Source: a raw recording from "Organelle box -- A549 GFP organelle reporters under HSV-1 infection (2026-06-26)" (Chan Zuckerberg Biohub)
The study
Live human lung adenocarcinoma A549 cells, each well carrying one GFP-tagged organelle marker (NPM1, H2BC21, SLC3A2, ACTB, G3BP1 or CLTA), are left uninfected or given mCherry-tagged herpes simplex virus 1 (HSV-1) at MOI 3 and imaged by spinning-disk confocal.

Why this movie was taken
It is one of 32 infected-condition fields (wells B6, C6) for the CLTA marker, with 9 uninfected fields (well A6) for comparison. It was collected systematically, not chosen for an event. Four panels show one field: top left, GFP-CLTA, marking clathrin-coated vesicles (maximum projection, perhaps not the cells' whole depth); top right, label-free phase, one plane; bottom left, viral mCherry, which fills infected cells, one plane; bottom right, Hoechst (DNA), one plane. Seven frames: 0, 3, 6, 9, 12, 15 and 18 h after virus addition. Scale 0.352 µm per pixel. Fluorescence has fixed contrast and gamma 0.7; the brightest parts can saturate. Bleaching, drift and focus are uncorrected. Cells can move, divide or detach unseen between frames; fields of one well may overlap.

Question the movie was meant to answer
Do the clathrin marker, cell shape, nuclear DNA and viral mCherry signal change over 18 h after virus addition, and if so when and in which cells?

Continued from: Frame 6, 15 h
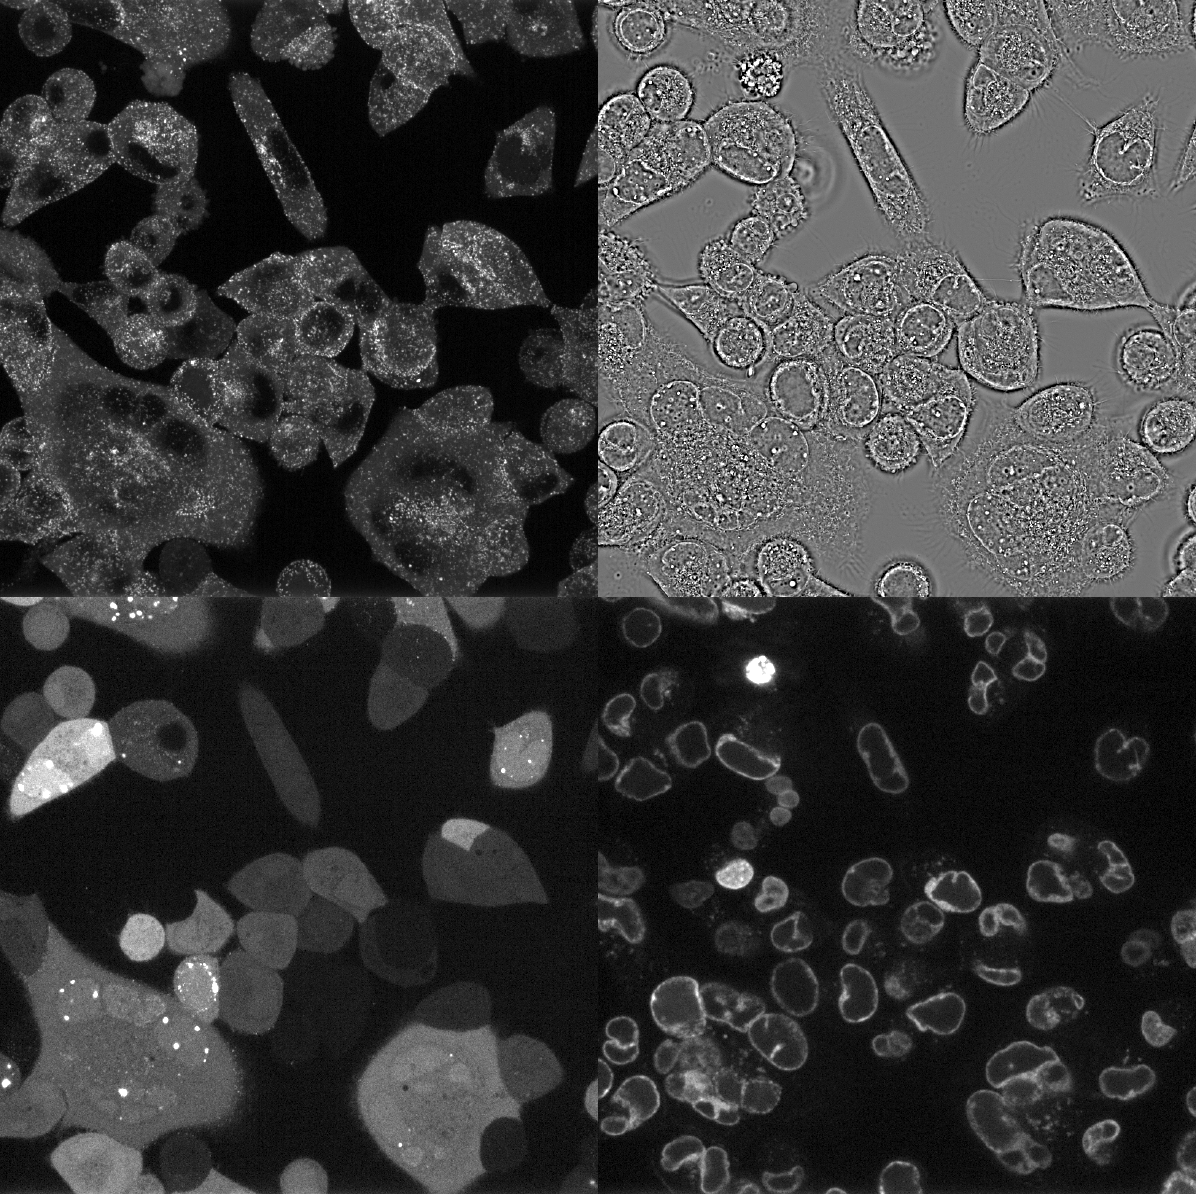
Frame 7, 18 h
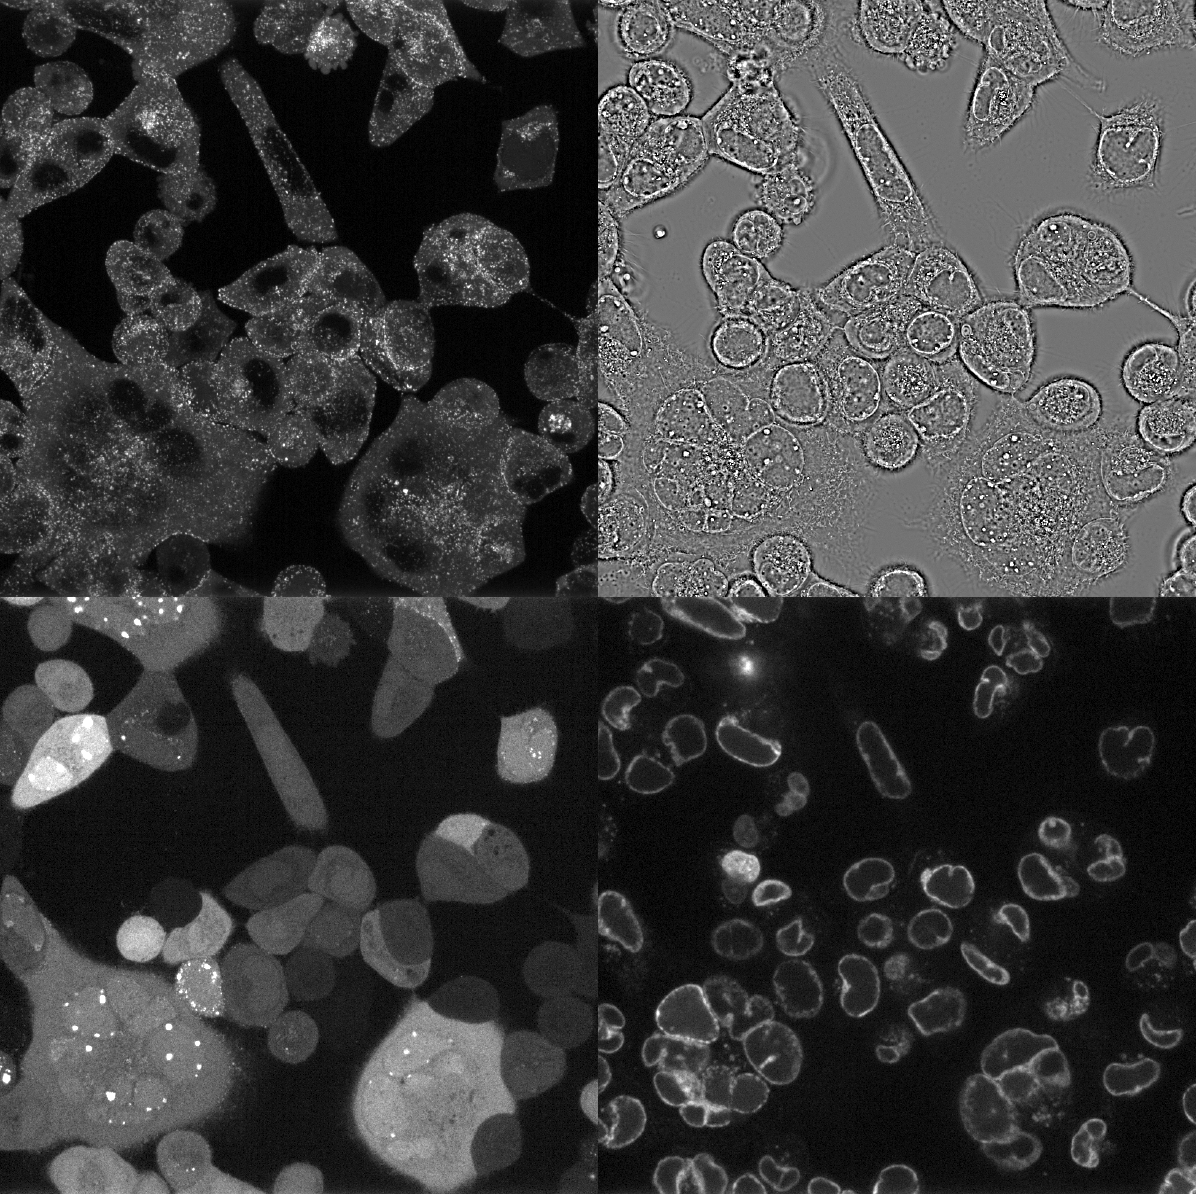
About nine in ten nuclei now lie in cells with reporter expression, so much of the earlier delay was a difference in timing. Several cells that were near background at 15 h are weakly mCherry-positive, and the lower-right syncytium has brightened and gained nuclear spots. The clearest exceptions are a few small cells in a chain, which remain mCherry-negative and keep evenly stained chromatin without strong rims. Viral gene expression probably failed or has not begun in them.

Both large syncytia keep their nuclei closely grouped. In the left one the rosette of rimmed nuclei persists around a granular centre containing clathrin puncta, probably because microtubule motors pull nuclei and endosomes toward pooled centrosomes.

Fusion remains selective: sharp mCherry steps still separate abutting cells. The crescent-shaped cell, with its flattened nucleus, has brightened while the neighbour it wraps stays dim, so a possible cell-in-cell arrangement persists without mixing. The tightly packed group at the right has rounded, leaving a thin tether, and its two parts now differ more clearly in mCherry.

A blebbing cell at the upper edge may be dying. Clathrin puncta persist in most cells, so late infection rearranges their distribution without broadly removing them.

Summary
HSV-1 turns these A549 cells from a flat epithelial sheet into late-infected single cells and syncytia, one cell at a time. At 0 h clathrin puncta and juxtanuclear clusters fill a near-confluent sheet without detectable mCherry. The sheet loosens at 3 h and retracts widely by 6 h, when only a few cells express the reporter. Gaps grow from about 1% of the field to 14% at 6 h and 37% at 12 h, then stop growing. Two uninfected fields did the opposite, closing their gaps to 2-3% by 18 h, so early viral effects on adhesion or the cytoskeleton are the likely cause.

Expression reaches a large minority at 9 h, about half at 12 h and about nine in ten nuclei by 18 h. Meanwhile host chromatin shifts to the nuclear edge, clearly from 9 h and in most nuclei by 15 h, probably as viral replication compartments fill the interior; such margination is known from other work (PMC6832731). A multinucleated area appears at 9 h, two probable syncytia are present by 12 h, and a rosette of nuclei is evident in one by 15 h, which suggests pooled cytoskeletal control. Clathrin coats persist while the membranes carrying them are rearranged.

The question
Yes, all four features change. Cell shape changes first (3-6 h), mostly in cells without visible mCherry. mCherry is faint in one cell at 3 h, clear at 6 h and present in most cells by 18 h, with strong differences between cells; a few small cells stay negative without strong chromatin rims. Nuclear rims are suggestive at 6 h, clearer at 9 h and widespread at 15-18 h, sometimes in weakly positive cells. Clathrin puncta persist throughout. Prominent juxtanuclear clusters remain at 3-6 h but become fewer by 18 h, and in syncytia puncta concentrate among the nuclei from 12 h. Median clathrin signal within cells falls by about a quarter over 18 h, but cell shape and projection depth could contribute. Uninfected fields show no mCherry, no comparable spread of rims, no retraction and no such clathrin fall, and two other infected fields, one from a second well, repeat the sequence. The controls come from one well and began sparser, so early density differences remain a caveat.

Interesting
1. Reporter spots lie over nuclei, first as fine puncta at 6 h, then as bright spots in rimmed nuclei at 9 h. They could be capsid-protein assemblies or reporter aggregates; some tagged VP26 proteins aggregate in nuclei (PMC3432071). Nuclear position is fairly likely; identity is unknown. Identify the tagged protein, then stain for capsid protein, ICP8 and lamin in confocal stacks.

2. Nuclei form a rosette around clathrin-rich cytoplasm in the left syncytium (15-18 h), suggesting that motors cluster nuclei and endosomes around pooled centrosomes. The arrangement is clear; the mechanism is a guess. Label centrosomes and microtubules, and inhibit dynein or depolymerise microtubules after fusion.

3. Fusion is selective. Sharp mCherry steps persist beside both syncytia, and a crescent-shaped cell wraps a dimmer one from 15 h. Neighbours may differ in glycoprotein display, receptors or infection stage, and the crescent may be cell-in-cell engulfment. The boundaries are convincing; engulfment is uncertain. Mix differently labelled cells, block gB or gD, and image membranes in 3D at short intervals.

